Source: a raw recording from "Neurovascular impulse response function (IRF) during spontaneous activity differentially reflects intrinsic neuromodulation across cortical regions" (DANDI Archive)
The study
The authors image the dorsal cortex of awake, head-fixed mice during spontaneous activity, recording neuronal calcium, a neuromodulator (norepinephrine or acetylcholine) and hemoglobin together, with pupil size, whisking and body movement. They ask whether the coupling between neuronal activity and blood vessels depends on neuromodulation and arousal, and differs across regions.

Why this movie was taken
It is one recording of many, not chosen for its content, and may be uneventful. Female Thy1-jRGECO1a mouse with a GRAB-ACh sensor; no stimulus. Four panels show the same hemisphere (front up, midline left): neuronal calcium (jRGECO1a dF/F), acetylcholine (GRAB-ACh dF/F), total hemoglobin change (blood volume) and deoxyhemoglobin change; brighter means more. Vessel outlines or dimming in panels 1-2 can be artefacts. Excerpt of 33.6 s, 169 frames about 0.2 s apart, each averaging two; lightly smoothed, fixed grey scale per panel, black outside the mask. Single cells are not resolved; scale unknown. Pupil diameter (not shown; run median 0.35) is about 0.8 until 5 s, 0.5-0.6 until 14 s, and 0.34-0.41 from about 17 s; whisking is slightly raised in the first 4 s, then mostly near its median.

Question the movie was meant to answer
How do calcium, acetylcholine, blood volume and deoxyhemoglobin vary over time and across the cortex, and how do they relate to one another and to pupil size?

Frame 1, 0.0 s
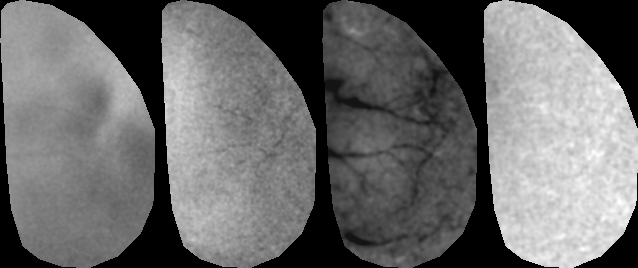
This is the dorsal cortex of one hemisphere in an awake mouse. Thy1-driven jRGECO1a reports pooled calcium, and so spiking and dendritic activity, in mainly excitatory neurons. GRAB-ACh reports acetylcholine, released in cortex mostly by basal forebrain axons. In other work, active neurons and their neighbours signal arterioles to dilate; blood volume then rises within a second or two, and inflow usually exceeds oxygen use, so deoxyhemoglobin falls. Acetylcholine rises with arousal and can reshape both firing and vessel tone. The recording asks how tightly these signals stay linked as arousal drifts without a stimulus.

The mouse starts aroused, with a wide pupil and slightly raised whisking. Acetylcholine is higher along the midline and in posterior cortex than laterally, so cholinergic tone is not uniform. Neuronal calcium is patchy: two lateral areas, probably within somatosensory cortex, are quieter than the active strip between them. Blood volume is low on its scale, lowest along the large surface vessels, while deoxyhemoglobin is high almost everywhere and somewhat lower frontomedially. That pairing suggests a poorly supplied moment, perhaps from arousal-related constriction or a lagging response to earlier activity; one frame cannot separate these.

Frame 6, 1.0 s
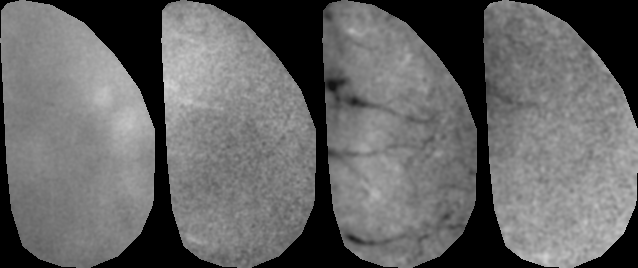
Fresh blood is now reaching the cortex. Blood volume climbs from about 0.4 s across nearly all of it, most clearly in medial and posterior tissue between the large vessels, and deoxyhemoglobin stays high until 0.6 s, then drops, furthest frontomedially. That order fits arterioles dilating first and oxygenated inflow then washing out deoxyhemoglobin. The poorly supplied state was therefore brief, which favours a lagging response over sustained constriction.

Acetylcholine surges, strongest in frontomedial cortex at 0.4-0.6 s, then falls by 1.0 s, most in central and posterior cortex. This looks like a phasic cholinergic burst while the pupil stays wide, although rising hemoglobin absorption could exaggerate the quick fall.

Neuronal activity passes from frontal and anterolateral-edge neurons at 0.2-0.4 s to medial and central neurons at 0.6 s, while the lateral, probably somatosensory, area is at its quietest at 0.2 s; calcium then settles by 0.8 s. By 1.0 s the previously quiet lateral areas switch on, too late to have driven this inflow, and even the medial firing barely precedes it. The broad vascular rise probably reflects earlier activity, arousal-related signals, or both.

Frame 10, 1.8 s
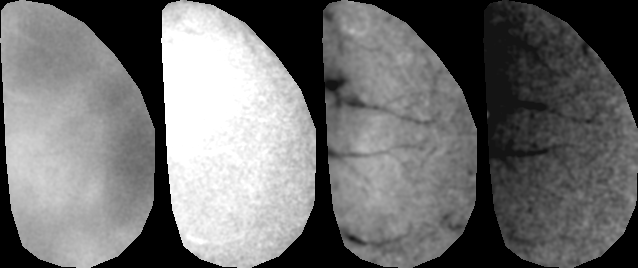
Acetylcholine now surges across most of the cortex. It changes little until 1.4 s, rises at 1.6 s and by 1.8 s exceeds the scale over medial and frontal cortex, while the lateral and far frontal edges lag. With the pupil still wide, this fits a strong basal forebrain volley that dwarfs the earlier burst.

Neuronal activity shifts as acetylcholine climbs. The lateral, probably somatosensory, areas peak near 1.2 s and are quiet by 1.6-1.8 s, while medial and posterior neurons become more active. Cholinergic input may drive this shift, or both may follow a common arousal signal.

Deoxyhemoglobin keeps falling through the whole cortex, most frontomedially. From about 1.0 s the large vessels running to the midline fall further than the tissue beside them, as draining veins would once oxygenated blood reaches them. Blood volume barely changes, implying faster flow and oxygenated blood replacing deoxygenated. The 1.6-1.8 s drop coincides with the acetylcholine jump, and the vessels are bright in acetylcholine exactly where they are dark in deoxyhemoglobin, so imperfect optical separation may exaggerate both. In other work, an inert green marker alone changes about as much as acetylcholine sensors do when vessels change (PMC12119086).

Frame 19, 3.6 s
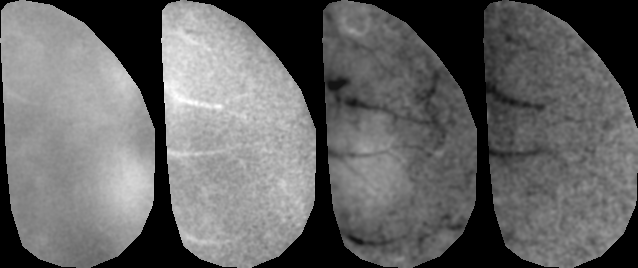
Blood supply is becoming regional as the cholinergic surge ebbs. Acetylcholine falls sharply by 2.0 s, then more slowly, persisting longest frontomedially until 3.2 s. Release has probably slackened while cholinesterase clears the transmitter. The large vessels stay bright in this signal yet dark in deoxyhemoglobin, strengthening the suspicion that hemoglobin correction inflated the surge.

Neurons in posteromedial cortex remain active at 2.0 s, then quieten. Anterolateral neurons fire briefly at 2.4-2.6 s, calcium evens out by 2.8-3.2 s, and by 3.6 s a posterolateral, probably somatosensory, area switches on. These bursts therefore do not simply track acetylcholine.

Blood volume holds up in a medial-to-posterior patch overlapping the earlier calcium activity, but drops from about 3.0 s in frontal and lateral cortex. The patch was already better filled before those neurons fired, yet its lead over the rest of the cortex grows to its largest at 3.0-3.4 s, over a second after their calcium peaked at 1.8 s; that added lead fits local neurovascular coupling. Elsewhere, falling volume and rebounding deoxyhemoglobin suggest arterioles narrowing, perhaps under noradrenergic tone, which is not measured here. The new posterolateral activity has no blood response yet.

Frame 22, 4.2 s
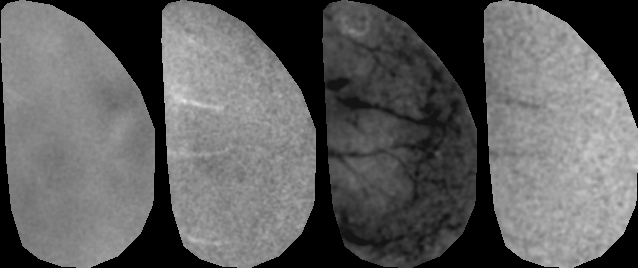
Blood is now draining from the cortex faster than it is replaced. Blood volume falls everywhere, most steeply from 3.8 to 4.0 s; it ends lowest in lateral cortex and along the large vessels, but central and posteromedial tissue, fuller before, loses most. Deoxyhemoglobin rises by a similar amount in every region, about 2 uM, and stays highest laterally. Falling volume with rising deoxyhemoglobin means oxygenated blood is lost, as expected if arterioles narrow while tissue keeps using oxygen. The medial-to-posterior patch also fades, though it stays better filled than its surroundings, so local dilation is probably being overridden by a wider constriction. In other work, one cortex-wide component of mouse hemodynamics follows pupil size (PMC4922613). The step is fast for vessel-wall movement alone, and acetylcholine drops in the same 0.2 s, so shared optical error may sharpen both.

Neurons fire in brief, shifting bursts: the posterolateral area fades as central cortex activates at 3.8 s, then frontomedial cortex at 4.0 s, and calcium is low and even by 4.2 s. This may be a travelling wave or separate events. Blood volume falls even over these active areas, though a local response could still be pending.

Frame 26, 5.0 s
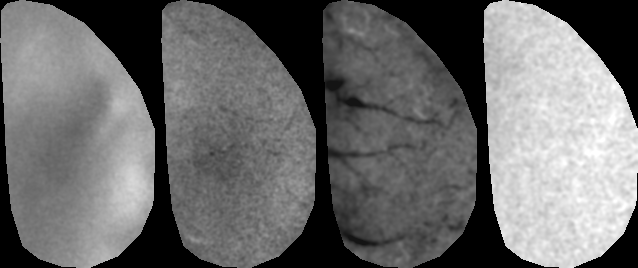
Acetylcholine is draining away as arousal starts to wane. GRAB-ACh falls steadily across the hemisphere, most in central to posteromedial cortex, just as the pupil begins to leave its widest state; basal forebrain release has probably slackened. Deoxyhemoglobin rises in mirror image, and the vessel traces fade from both signals together, so hemoglobin crosstalk may exaggerate the fall.

Blood volume partly recovers, most in lateral cortex, where it had been lowest, and hardly at all medially; large vessels stay low. Rising volume with rising deoxyhemoglobin suggests that the added blood is poorly oxygenated: flow probably remains slow while tissue keeps extracting oxygen, perhaps with some venous pooling. The rapid drainage seen at 4.2 s has therefore stopped, though volume is not restored.

Lateral, probably somatosensory, neurons burst at 4.4 s. The active area extends posteriorly at 4.6 s, with a weaker frontomedial partner, goes quiet at 4.8 s and returns posterolaterally by 5.0 s. Refilling has begun by 4.4 s, too early to be this burst's response; the 3.6 s posterolateral activity could contribute.

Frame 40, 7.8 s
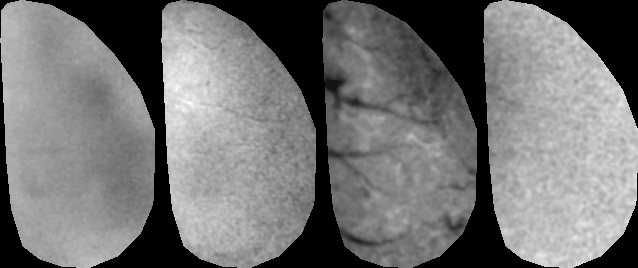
Blood supply is now following recent neuronal activity more closely. The main neuronal event is a rise across most of the hemisphere at 6.2-6.6 s, growing out of a strip from frontomedial to posterolateral cortex that is already active at 6.0 s; anterolateral neurons join only then, and are otherwise mostly quiet. Central to lateral patches fire again at 6.8-7.4 s. Blood volume dips at 6.0 s, most along anterolateral vessels, then refills from 6.6-6.8 s. By 7.8 s it is highest in central and posterior cortex and lowest anterolaterally. A lag of about a second in partly matching areas fits neurovascular coupling, although frontomedial and posteromedial filling also suggests a broader dilation. Deoxyhemoglobin falls from 7.2 s and further by 7.8 s, so oxygenated inflow is probably outpacing use.

Acetylcholine bottoms out posteromedially at 5.6-5.8 s, partly recovers, dips again at 7.2 s, then surges by 7.8 s, strongest frontomedially. The pupil is already smaller, so cholinergic volleys do not require its widest state. Deoxyhemoglobin also falls most frontomedially, so crosstalk may inflate the surge, but its drop at 7.2 s, while acetylcholine was still falling, argues against crosstalk alone.

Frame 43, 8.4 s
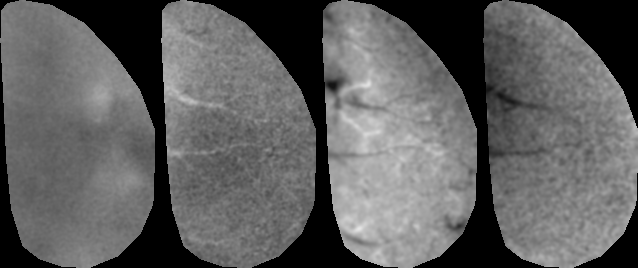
Arterioles are probably dilating across the cortex, and a strong wave of oxygenated blood follows. Blood volume climbs fastest from 7.8 to 8.2 s, and thin branching vessels, probably pial arterioles, stand out as they fill. Central and posterior cortex fill most; anterolateral cortex rises but stays lowest. Deoxyhemoglobin falls throughout, deepest frontomedially, and by 8.4 s large vessels near the midline, probably draining veins, are low in it too. Inflow is therefore outpacing oxygen use.

The broad medial and posterior calcium elevation at 7.8 s and the acetylcholine surge both precede this filling, so either, or a shared arousal signal, could have driven it. Acetylcholine then falls steeply as blood arrives, although hemoglobin absorption may exaggerate this. Acetylcholine and deoxyhemoglobin now fall together in tissue, which weakens simple mirror-image crosstalk as the explanation there; only the vessel traces remain opposite.

Medial neurons quieten while lateral, probably somatosensory, neurons activate anterolaterally at 8.2 s, then in two patches by 8.4 s, too late to have started the inflow.

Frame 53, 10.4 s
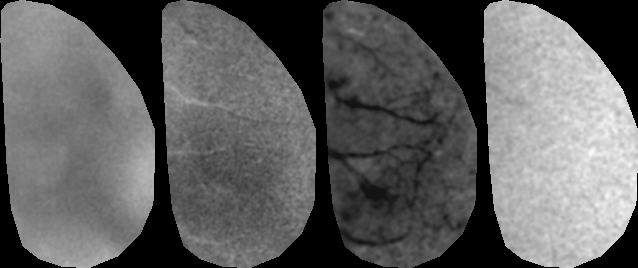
The wave of oxygenated blood ends and the supply reverses. Deoxyhemoglobin first falls further, reaching its low at 8.8-9.2 s, deepest frontomedially and in the probable draining veins, while blood volume is already slipping everywhere by 9.0 s. Volume then drops in steps to 9.8 s, ending lowest along anterolateral vessels, and deoxyhemoglobin climbs steeply by 10.4 s. The veins stay oxygenated until about 9.8 s, as expected if they still carry the earlier inflow. Arterioles are probably narrowing while tissue keeps extracting oxygen. One small posteromedial site, around a branching vessel, empties ahead of its surroundings from about 9.0 s and is the lowest point there by 10.4 s.

Neurons do the opposite: after a quiet spell at 9.0 s, calcium rises along the lateral edge at 9.4 s, in frontal and anterolateral cortex by 10.0 s, then most strongly along the lateral, probably somatosensory, edge at 10.2 s beside a central low. Constriction begins before these bursts, and the weaker lateral firing of 8.2-8.8 s brings no local filling, so a wider influence, perhaps noradrenergic, seems to override coupling.

Acetylcholine changes little while deoxyhemoglobin bottoms and recovers, so it is no simple mirror image here; only the last step, at 10.4 s, is opposite in both.

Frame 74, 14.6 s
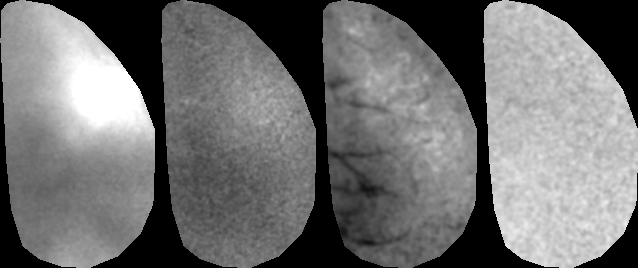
Neuronal activity is becoming larger and more synchronous as the pupil narrows. Lateral, probably somatosensory, neurons fire repeatedly until about 11.4 s, central ones join at 11.4 s, and frontomedial and posterolateral neurons at 11.8 s flank a deep quiet. A frontomedial-to-central arc is strong at 12.0-12.2 s, most of the frontal and lateral cortex at 13.6 s, and by 14.6 s anterolateral neurons, probably in somatosensory and neighbouring motor cortex, produce a burst exceeding the scale. Such swings fit cortex drifting toward quieter wakefulness.

Lateral cortex fills first, from 10.6 to 11.4 s while the rest stays drained, about a second after the lateral bursts: local neurovascular coupling. Volume then recovers widely by 12.2-13.2 s, while deoxyhemoglobin peaks at 11.4 s and falls by 12.4 s, with draining veins low at 13.2 s. From 13.8 s posteromedial cortex loses blood, its small early-emptying site most, whereas fine anterolateral branches fill from 14.4 s, too soon for the 14.6 s burst and better matched to the 13.6 s firing.

Acetylcholine peaks briefly at 12.2 s, then ebbs posteromedially. Similar calcium at 12.0 s came without that rise, so some release is likely, but its shape and its patches at 14.0-14.6 s resemble calcium, so signal crosstalk remains possible.

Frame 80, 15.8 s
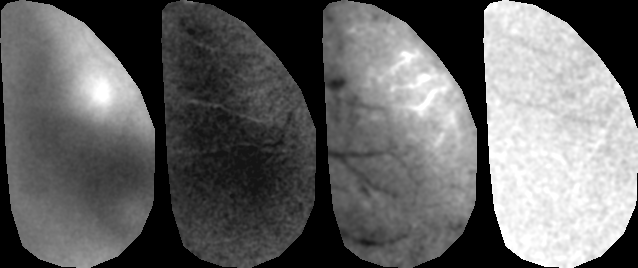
Local neurovascular coupling is now clear: the anterolateral burst is followed by dilation of the vessels over it. Those neurons stay strongly active until 15.0 s and fade by 15.2 s, while fine branching vessels above them, probably pial arterioles, fill steeply from about 15.0 s and are most engorged at 15.6-15.8 s, about a second after the calcium peak at 14.6-14.8 s. The weaker filling already under way at 14.4-14.6 s started before that peak, so earlier firing probably primed it and the burst then enlarged it. Posteromedial vessels also refill modestly, so a broader influence probably contributes.

Deoxyhemoglobin nevertheless rises almost everywhere, slightly less anteriorly. Oxygen extraction is probably still outpacing delivery, with washout pending.

Neuronal activity jumps posteromedially at 14.8 s, to the lateral edge at 15.2 s, then back to a smaller anterolateral focus by 15.8 s, while central and posterolateral neurons quieten.

Acetylcholine drops, most steeply by 15.8 s, as expected with waning arousal, although hemoglobin crosstalk may deepen the fall. Its faint lateral patch at 15.2 s coincides with the calcium burst, making signal crosstalk a strong possibility.

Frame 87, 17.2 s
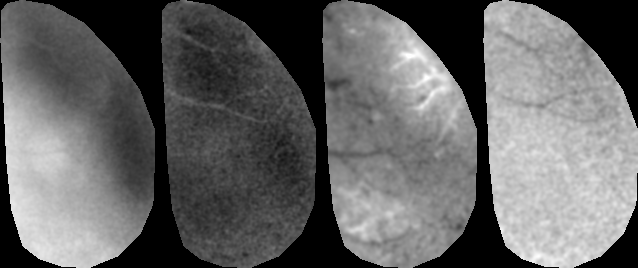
The washout pending at 15.8 s now arrives. Anterolateral vessels, probably pial arterioles, stay engorged through about 16.8 s and slim by 17.2 s, while deoxyhemoglobin falls everywhere, furthest anteriorly. Large vessels converging on the midline from the dilated area drop below the surrounding tissue, probably veins carrying oxygenated blood away. Delivery therefore outpaces extraction a second or so after dilation.

Posteromedial cortex has been refilling steadily, and from about 16.8 s its fine vessels also brighten in a second local dilation. Posteromedial neurons are active from 16.2 s, burst strongly at 16.6 s and again, with medial and posterior cortex, at 17.2 s. The dilation precedes the 17.2 s burst, so the 16.2-16.6 s firing, on top of the slower refilling, is the likelier cause.

Anterolateral neurons fire repeatedly, at 15.8, 16.4 and more weakly 17.0 s, while lateral neurons are mostly quiet. This alternation fits slow cortical fluctuations as the pupil becomes small, although sampling is too coarse to establish a rhythm.

Acetylcholine recovers modestly by 16.6 s, mainly centrally and posteriorly, and is falling again by 17.2 s. Its lateral and frontomedial lows overlap calcium lows, so crosstalk remains possible.

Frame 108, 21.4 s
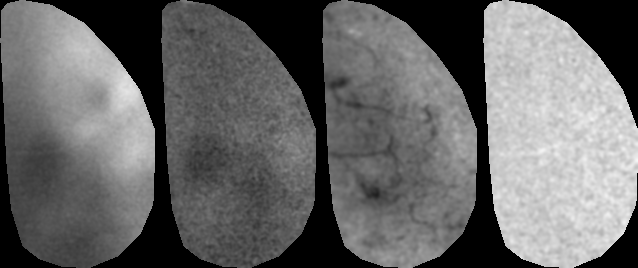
The posteromedial dilation grows into a strong local blood response, then collapses. Fine vessels there, probably pial arterioles, and the tissue around them fill past the scale by 18.0 s, about a second after the 17.2 s burst; still broader firing at 17.6 s, posterolateral most, probably prolongs it. Deoxyhemoglobin there is lowest at 18.0-18.6 s, so inflow outpaces extraction. Filling then shrinks toward the posterior midline by 19.2 s and is gone by 20.8 s, while deoxyhemoglobin rebounds everywhere. A medial and posteromedial burst at 19.0 s, as strong as the 17.2 s one, does not sustain it, so the same neurons no longer command the same blood.

Activity visits an anterolateral focus at 18.0 s and the lateral and posterior edges before that medial burst. Lateral, probably somatosensory, neurons then fire very strongly at 19.6 s, more locally at 20.0 s and strongly again at 20.8-21.0 s as medial neurons quieten; by 21.4 s frontal and anterolateral neurons join. The 19.6 s burst brings only slight lateral filling, and the response to the later one is pending.

Acetylcholine dips posteromedially at 18.0 s, where hemoglobin absorption could contribute, and again at 20.8 s without extra blood. The second dip matches low calcium, suggesting linked release or calcium crosstalk. Its broad recovery by 21.4 s, despite high deoxyhemoglobin and a small pupil, weakens simple mirror-image crosstalk.

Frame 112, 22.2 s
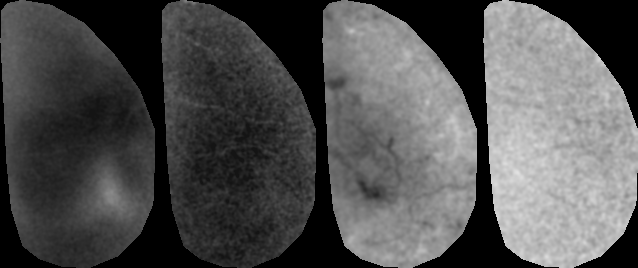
The lateral filling still missing at 21.4 s now arrives, about a second after lateral neurons fired at 20.8 s, which again fits local neurovascular coupling. Blood volume rises along the lateral edge from 21.6 s, then across lateral and frontal cortex, while central and posteromedial tissue stays poorly filled. Deoxyhemoglobin starts to fall by 22.0 s, mainly frontally and laterally, so oxygenated inflow is beginning to outpace extraction there.

The neurons that probably called for this blood have already gone quiet. Frontal and anterolateral calcium drops within 0.6 s to a deep low along the anterolateral edge at 22.0 s, and the low reaches central cortex by 22.2 s. This resembles a shared silent period of quiet wakefulness, perhaps a cortical down state. A posterolateral focus fires at 22.2 s, too late to explain the inflow.

Acetylcholine falls laterally by 21.8-22.0 s, then centrally and medially. Release may be slackening, but hemoglobin absorption and calcium crosstalk could both contribute; the newly bright vessel traces suggest imperfect hemoglobin correction.

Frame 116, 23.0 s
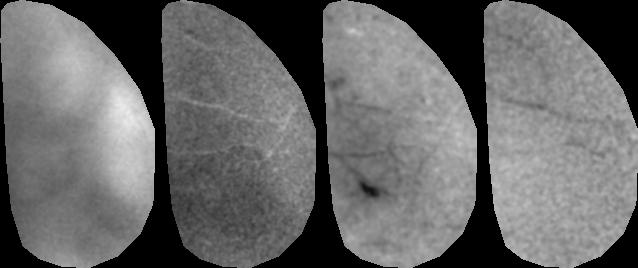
Cortical neurons leave the silent period together, as expected if it was a shared down state ending in an up state, though calcium alone cannot prove that. Calcium rises across most of the hemisphere within 0.2 s, the posterolateral focus gives way, and a small lateral area lags at 22.4 s. Activity then concentrates in an anterolateral focus at 22.6 s, extends along the lateral edge by 22.8 s and becomes a strong lateral, probably somatosensory, burst with a weaker frontal partner at 23.0 s.

Oxygenated blood is meanwhile washing through. Deoxyhemoglobin falls broadly, most frontally, and the vessels crossing toward the midline drop below nearby tissue, as draining veins would. Blood volume changes little, so replacement of deoxygenated blood probably dominates over further dilation. The firing at 20.8-21.4 s is the likelier cause; the new burst is too recent.

Acetylcholine recovers frontally and laterally, staying low posteromedially. Renewed release is possible, but its overlap with calcium and its bright vessel traces leave crosstalk open.

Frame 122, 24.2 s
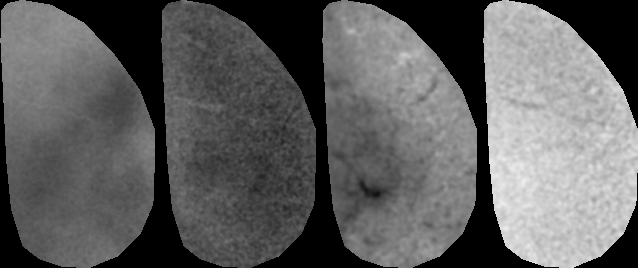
The washout ends and the supply reverses: deoxyhemoglobin climbs from about 23.4 s, reaching high levels across the cortex by 24.2 s, most posteromedially, while vessels crossing toward the midline stay lower, as veins still carrying the earlier inflow would. Blood volume falls in medial and central tissue, so arterioles there are probably narrowing while extraction continues. Fine anterolateral branches fill from about 23.6 s, but the strong lateral burst at 23.0 s has brought no clear lateral filling after 1.2 s. That response is late, weak or overridden.

Neurons keep alternating between brief regional bursts and silence. Lateral firing fades by 23.2 s as posteromedial neurons fall quiet; an anterolateral focus peaks at 23.4 s with a posterior-edge partner, then shrinks. A frontomedial-to-central strip peaks at 24.0 s beside a quiet lateral edge, and calcium drops by 24.2 s. Activity may travel or arise separately.

Acetylcholine follows calcium closely, dipping posteromedially at 23.2 s, rising centrally at 24.0 s and falling at 24.2 s. Such fast matching favours calcium crosstalk, though linked release remains possible.

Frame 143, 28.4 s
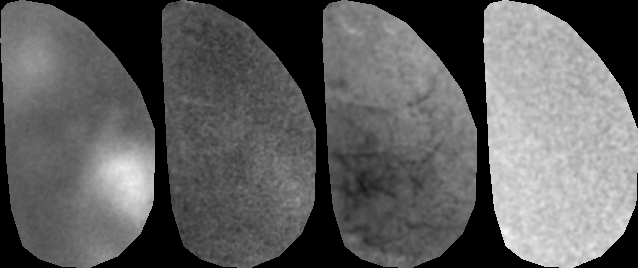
Neurons keep firing in regional bursts separated by silence, and blood follows some of them but not others, as the pupil stays fairly small. Anterolateral neurons burst strongly at 24.8 s, a posterolateral focus follows at 25.0 s, and frontomedial and lateral neurons are active by 25.6 s. Lateral, probably somatosensory, neurons burst most strongly at 26.0 s, then fall deeply silent at 27.0-27.2 s. A central-to-anterolateral focus fires at 28.0 s, and a strong posterolateral burst appears at 28.4 s with a weaker frontomedial partner.

Blood fills the whole hemisphere by 27.0 s, lateral cortex most, rising there by about 1.5 uM a second after the 26.0 s burst; this fits local coupling on top of a broader dilation. Deoxyhemoglobin eases by nearly 1 uM by 27.4 s, a modest washout. By contrast, the anterolateral burst at 24.8 s brings little filling by 25.6 s, so burst size alone does not set the response. Volume falls again everywhere by 28.4 s, posteromedial tissue and large vessels lowest, probably through renewed constriction; the new burst's response is still pending.

Acetylcholine rises posteromedially at 25.0 and 26.2 s without matching calcium, which favours some genuine release. Its lateral dip at 27.0 s and faint patch at 28.4 s follow calcium, so crosstalk remains likely there.

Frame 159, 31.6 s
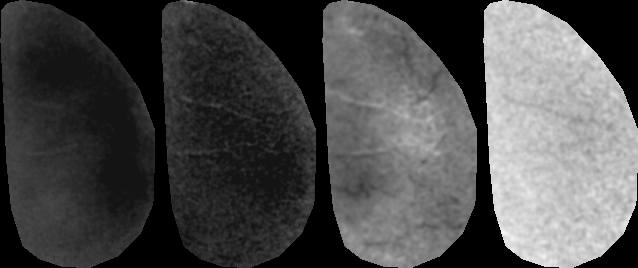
Neurons fall into the deepest silence of these notes, consistent with a strong down state in quiet wakefulness. The posterolateral burst is over by 29.0 s, and silence moves from anterolateral cortex to the lateral edge by 30.0 s while a central-to-posterolateral strip stays active. Calcium drops broadly at 30.6 s, central and posterior neurons rebound at 30.8 s, then nearly the whole hemisphere is quiet by 31.6 s, lateral cortex most.

Blood arrives as firing stops. Central-to-lateral cortex starts filling by 31.0 s and its fine branches are engorged by 31.6 s, a plausible response to central activity at 29.4-31.0 s. The posterolateral burst brought only weak filling, about a second later. Deoxyhemoglobin stays high until 31.2 s, then eases. It falls most along the vessels crossing to the midline, the same tree that cleared in earlier washouts, as draining veins would. Extra blood lies along almost the same line, perhaps in the vein itself or a companion artery.

Acetylcholine drops with calcium. Low release fits the small pupil, but calcium crosstalk and hemoglobin absorption remain possible.

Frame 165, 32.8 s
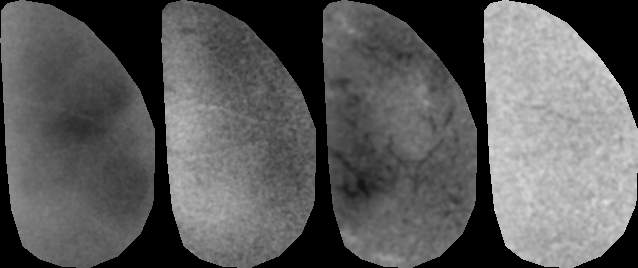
Basal forebrain axons probably release a fresh acetylcholine volley as cortical neurons leave the down state. GRAB-ACh stays low until 32.2 s, edges up, then jumps at 32.8 s across medial and posterior cortex, with lateral cortex lagging. Calcium is comparable or higher at 32.0 s without this signal, so calcium crosstalk alone is unlikely, although falling posteromedial blood absorption could inflate the jump. The pupil remains small, so its size does not predict each volley.

Neurons rebound within 0.2 s of the silence, most centrally. Frontal and lateral-edge activity drops again by 32.2 s, while an anterolateral focus persists until 32.6 s, then gives way to a local low beside moderate medial activity.

Arterioles probably constrict: the lines of extra blood along the crossing vessels are gone by 32.4 s, and posteromedial vessels drain deeply before the acetylcholine jump. The central-to-lateral patch stays relatively filled, consistent with local firing. Deoxyhemoglobin dips briefly, furthest in the midline-converging vessels at 31.8-32.0 s, then rebounds by 32.6 s, so a short pulse of oxygenated blood drains away and the washout fails.

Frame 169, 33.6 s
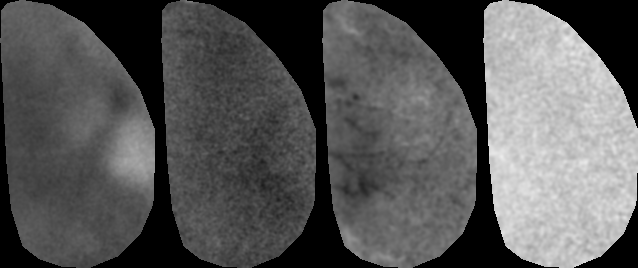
Cortical neurons drop into another probable down state and leave it as abruptly as before. Calcium sinks first in lateral and frontomedial cortex, and by 33.4 s frontal and lateral neurons are silent below the scale while posteromedial ones are partly spared. Within 0.2 s most regions rebound and lateral, probably somatosensory, neurons burst strongly beside a small area that is still quiet.

The acetylcholine volley is brief: GRAB-ACh fades from 33.0 s and is low everywhere by 33.6 s, as expected if release stops and cholinesterase clears it. It stays low over the lateral burst, so calcium crosstalk does not dominate here. Deoxyhemoglobin rises unevenly over the same time, however, so hemoglobin crosstalk may still deepen the drop.

Posteromedial and lateral vessels partly refill, so the constriction is probably easing. Deoxyhemoglobin is nevertheless about half a micromolar higher across the cortex by 33.6 s and highest medially and posteriorly, suggesting extraction still outpaces delivery, though the change is small. The lateral burst is too recent to have a blood response, and the excerpt ends before one could be seen.

